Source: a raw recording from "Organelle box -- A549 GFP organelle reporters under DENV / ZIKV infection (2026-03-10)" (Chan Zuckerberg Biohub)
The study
Live A549 human lung adenocarcinoma cells, each well carrying one GFP-tagged organelle marker, were imaged in 3D every 6 hours on a spinning-disk confocal. There were four conditions: two uninfected replicate wells, Dengue virus and Zika virus. For the ACTB marker there are 31 uninfected fields (wells A3, B3), 16 Dengue and 15 Zika.

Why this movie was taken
It is one uninfected control field, from well B3, for comparison with infected wells; it was not chosen for what it shows. Left: GFP-tagged ACTB, a marker for the actin cytoskeleton, as a maximum projection that may not span the cells' whole depth, shown with gamma 0.7; the brightest parts can saturate. Right: label-free phase of the same field, one plane, reconstructed from brightfield. Scale 0.353 µm per pixel. There are only 4 frames, at 0, 6, 12 and 18 h after the first; cells can move, divide or detach unseen between them. Filming began a few hours after virus was added to the infected wells. No nuclear or infection channel is shown, and bleaching, drift and focus are uncorrected. Fields of one well may overlap and are not independent replicates.

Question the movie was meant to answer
What do the GFP-actin signal, cell shape and cell arrangement look like over 18 h without virus?

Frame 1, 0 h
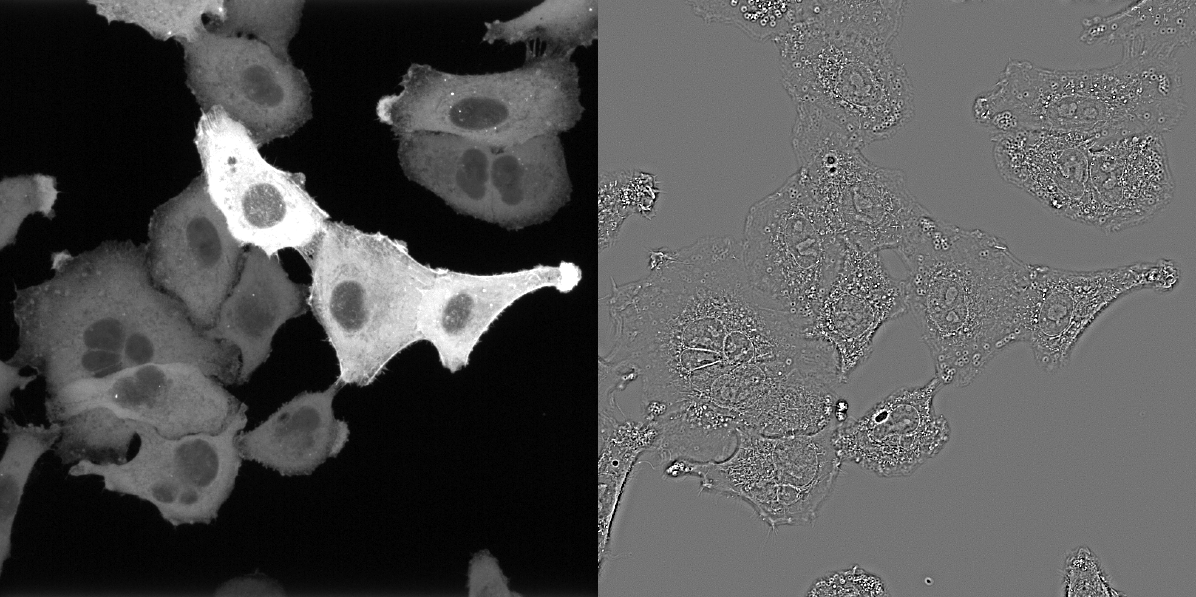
These A549 cells, an epithelial line from a human lung tumour, are spread and attached in small islands with bare substrate around them. Actin in such cells cycles between soluble monomers and filaments: branched networks push the edge forward, while myosin-loaded bundles pull against adhesions. GFP-ACTB reports both pools, so the diffuse cytoplasmic signal is probably largely monomer, while the nuclei stand out as darker ovals. Filaments show best in the brightest cells, as fine stress-fibre-like bundles, short spikes at the margin and bright rims along inward-curving free edges, an arrangement that suggests tension between adhesion sites. The cell at the end of the bright chain stretches into a narrow arm with an actin-rich tip; one frame cannot say whether that tip is advancing or retracting.

Neighbours differ several-fold in brightness, most likely because they express different amounts of the tagged protein rather than having that much more actin. Several cells hold two or more nuclei or nuclear lobes, most strikingly the large flat cell in the left-hand island. Failed cytokinesis could explain this, and no virus was added here. Phase shows granule-rich cytoplasm and no obvious rounded mitotic cell. The series now asks how shape, contacts and actin vary over 18 h without infection, the baseline for Dengue and Zika wells.

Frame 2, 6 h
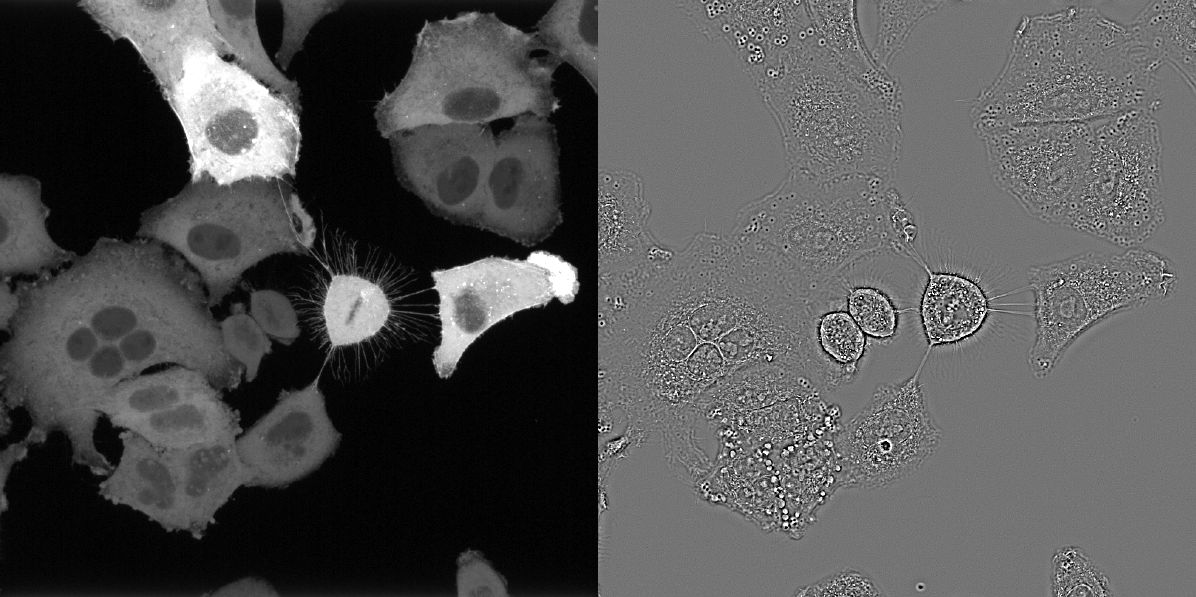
At least two cells have entered or just finished division, so this uninfected culture is proliferating. The middle cell of the bright chain has rounded into probable metaphase: GFP-ACTB fills the cell except for a narrow bar about 12 µm long, the expected shape of chromosomes aligned at the spindle equator. As it pulled in, it left actin-filled retraction fibres all around; these commonly hold a rounded cell to its old adhesion sites and can help orient the spindle (PMC7614879). Thicker strands to neighbours draw its outline into corners, suggesting tension. A brighter actin patch sits near one end of the plate, its role unclear.

Next to it, two small, rounded cells lie where one dim cell had been, probably its new daughters, though the cleavage itself went unseen. At the lower edge of the left island, the cell that held one large and two small nuclei has probably divided too: two irregular nuclei now lie on either side of a row of phase-bright granules that looks like a new border. Above it, a cell with one lobed nucleus now shows two long nuclei side by side, whether in one cell or two is unclear.

The brightest cell has moved about 30 µm away from the chain toward the upper neighbour. The arm of the end cell has roughly doubled in width, and its tip has broadened into an actin-rich, probably ruffling front that has advanced by only a few micrometres at most. The large flat cell keeps its four nuclei or lobes without dividing, so that state is stable over six hours.

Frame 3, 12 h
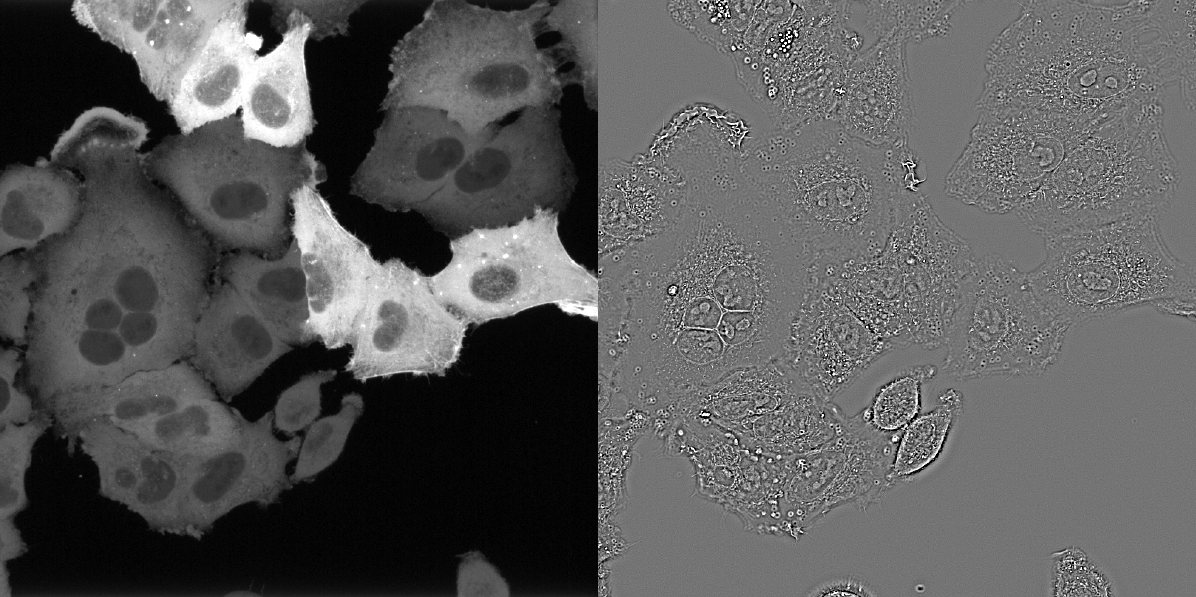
The divisions are finishing and the daughters are respreading, filling the gaps that rounding had opened; cells now cover about 59% of the field, up from 45% six hours earlier. Where the metaphase cell stood, two flat, similarly bright cells lie side by side, almost certainly its daughters, sharing its inherited GFP-ACTB. Their retraction-fibre halo is gone, replaced by fine bundles, marginal spikes and a bright inward-curving edge, which suggests rebuilt adhesions and tension; in other epithelial cells, daughters respread along these fibres into the mother's footprint (PMC7614879). Both nuclei are indented, for reasons unclear here. The earlier dim pair has also flattened, each with one clear nucleus, supporting their reading as daughters. The probable pair at the lower edge of the left island is unequal: one cell has a single smooth nucleus, the other a lobed nucleus with a small extra one.

Two further divisions probably happened unseen: the brightest cell is now two, and the lower single cell has been replaced by two small, still partly rounded cells, likely more recent.

The formerly armed cell has moved outward yet touches a daughter again. The four-lobed cell has pushed a broad tongue upward, tipped by an actin-rich, probably ruffling front, and still has not divided. At upper right, a thin dark line in GFP-ACTB runs from between the paired nuclei to the free margin, so these are most likely two adjoining cells.

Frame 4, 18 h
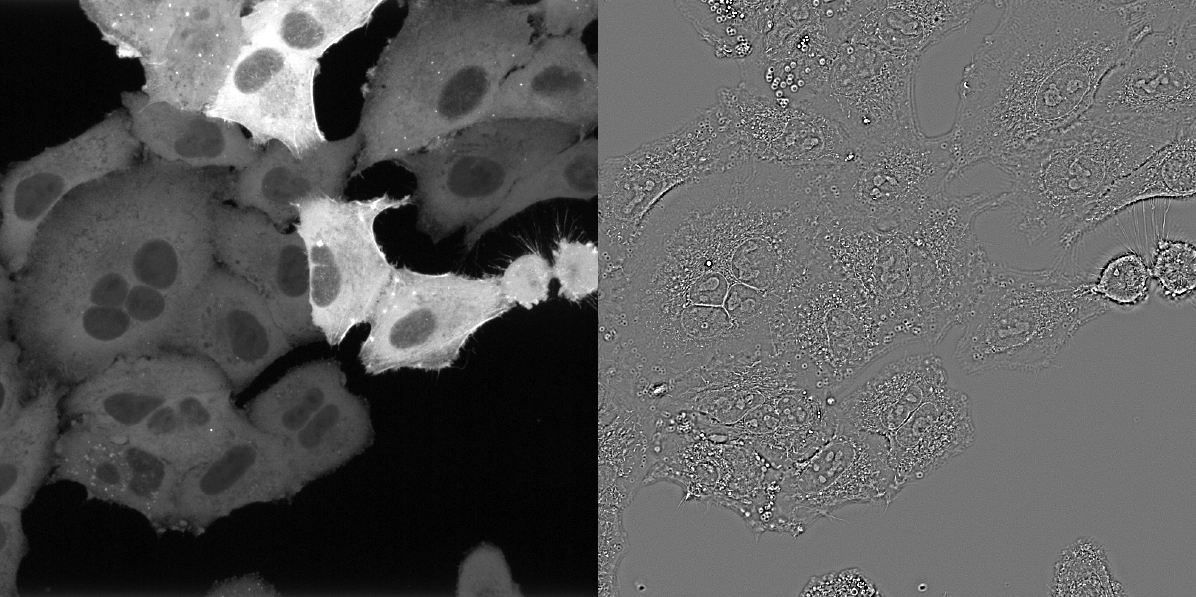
The outer bright cell, the one that once had the arm, has probably just divided, so proliferation continues to the last frame. Two rounded cells of similar brightness stand in its place, meeting at a narrow neck that suggests late cytokinesis; whether they have separated is not resolved. Actin-filled retraction fibres fan from both, marking the footprint of the spread mother, and small blebs, clearest on one, suggest local cortical pressure while it is still rounded.

The older bright daughters remain flat and bundle-rich. One nucleus has lost its indentation while the other keeps a crease, so this shape can be reversible. The lower small pair has respread into one smooth outline with two nuclei side by side. Phase shows a seam between them, but the same kind of seam runs between the lobes of the four-lobed cell, so two closely apposed cells and one cell rejoined after incomplete cytokinesis both remain possible. The dim cell above the four-lobed one has apparently become two, probably by an unseen division, although a neighbour moving in is not excluded.

At the lower edge of the left island, the cell with the small extra nucleus has filled with bright GFP-ACTB dots around its nuclei, about twenty where there were almost none. They could be actin-coated vesicles or aggregated tagged protein; the movie cannot say which.

The paired nuclei at upper right now appear well apart, in keeping with two cells, provided the one at the field edge is not a newcomer. The four-lobed cell has lost its ruffling front, its upward advance now bordered by neighbours, and still has not divided. Spreading has joined neighbouring islands: uninfected controls thus include rounding, blebbing, multinucleation and actin dots.

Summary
These A549 cells attach, pull and crawl with one actin system, then rebuild it around each division. At 0 h they lie in small spread islands, with diffuse GFP-ACTB (probably largely monomer), fine bundles and bright, inward-curving free edges that suggest tension. By 6 h a bright chain cell is in probable metaphase, rounded within a halo of retraction fibres and joined to neighbours by thicker strands; a dim neighbour has apparently just divided, and so, probably, has a multinucleate cell in the left island. By 12 h the bright and dim pairs of daughters have flattened, and the bright pair again shows bundles and marginal spikes, which suggests renewed adhesion. The brightest cell and a lower cell have also become pairs, probably by unseen divisions. By 18 h the lower pair has respread, as two cells or perhaps one binucleate cell; the formerly armed cell has become two rounded cells in probable late cytokinesis, and a further dim cell may have divided. Growth and spreading raise cell cover from about 44% to 64% of the field and bring islands together, while one large four-lobed cell persists undivided.

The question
The movie answers it partly. Without virus, most cells stay flat, with diffuse GFP-ACTB, darker nuclei, fine bundles and ruffling or spiky margins in all four frames. Shape changes mainly through migration and division: rounded or partly rounded cells at 6, 12 and 18 h, respreading at 12 and 18 h. Arrangement shifts from separate islands at 0 h to larger, joined ones at 12 and 18 h. Small blebs, retraction fibres, multinucleation and, late in one cell, a cluster of bright actin dots therefore occur without infection. Two other uninfected fields also fill in over 18 h, with rounded mitotic cells, and one of them has similar dots and cells that appear to hold several nuclei. No clear culture-wide actin collapse or cell loss appears. Six-hour gaps hide the transitions, uneven expression and uncorrected bleaching prevent reading brightness as actin amount, and one field cannot represent all controls or show what infection changes.

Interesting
1. The large cell keeps a cluster of four nuclei or lobes for 18 h without dividing, although the cluster rearranges. It may be arrested after failed cytokinesis, or simply cycling slowly. A nearby cell with one large and two small nuclei probably did divide by 6 h, so extra nuclei alone may not stop division. The persistence is clear, its cause unknown. DNA and lamin labels, a FUCCI cell-cycle reporter and longer filming would test this.

2. The bright daughters' nuclei at 12 h lie within about 10° of the axis perpendicular to the 6 h metaphase plate, close to the overall line of the mother's chain. Retained fibres and neighbour strands may have guided the spindle, but migration could also place the daughters there. Confidence is low from one cell. Labelled spindles, minute-scale imaging and laser cutting of fibres would test it.

3. All three bright chain cells probably divided within 18 h, and sisters have similar brightness. High GFP-ACTB therefore does not prevent division here, and expression level may mark lineage. Confidence is moderate, because some divisions went unseen. Nuclear tracking across many fields, comparing division rate and sister brightness with expression, would test it.

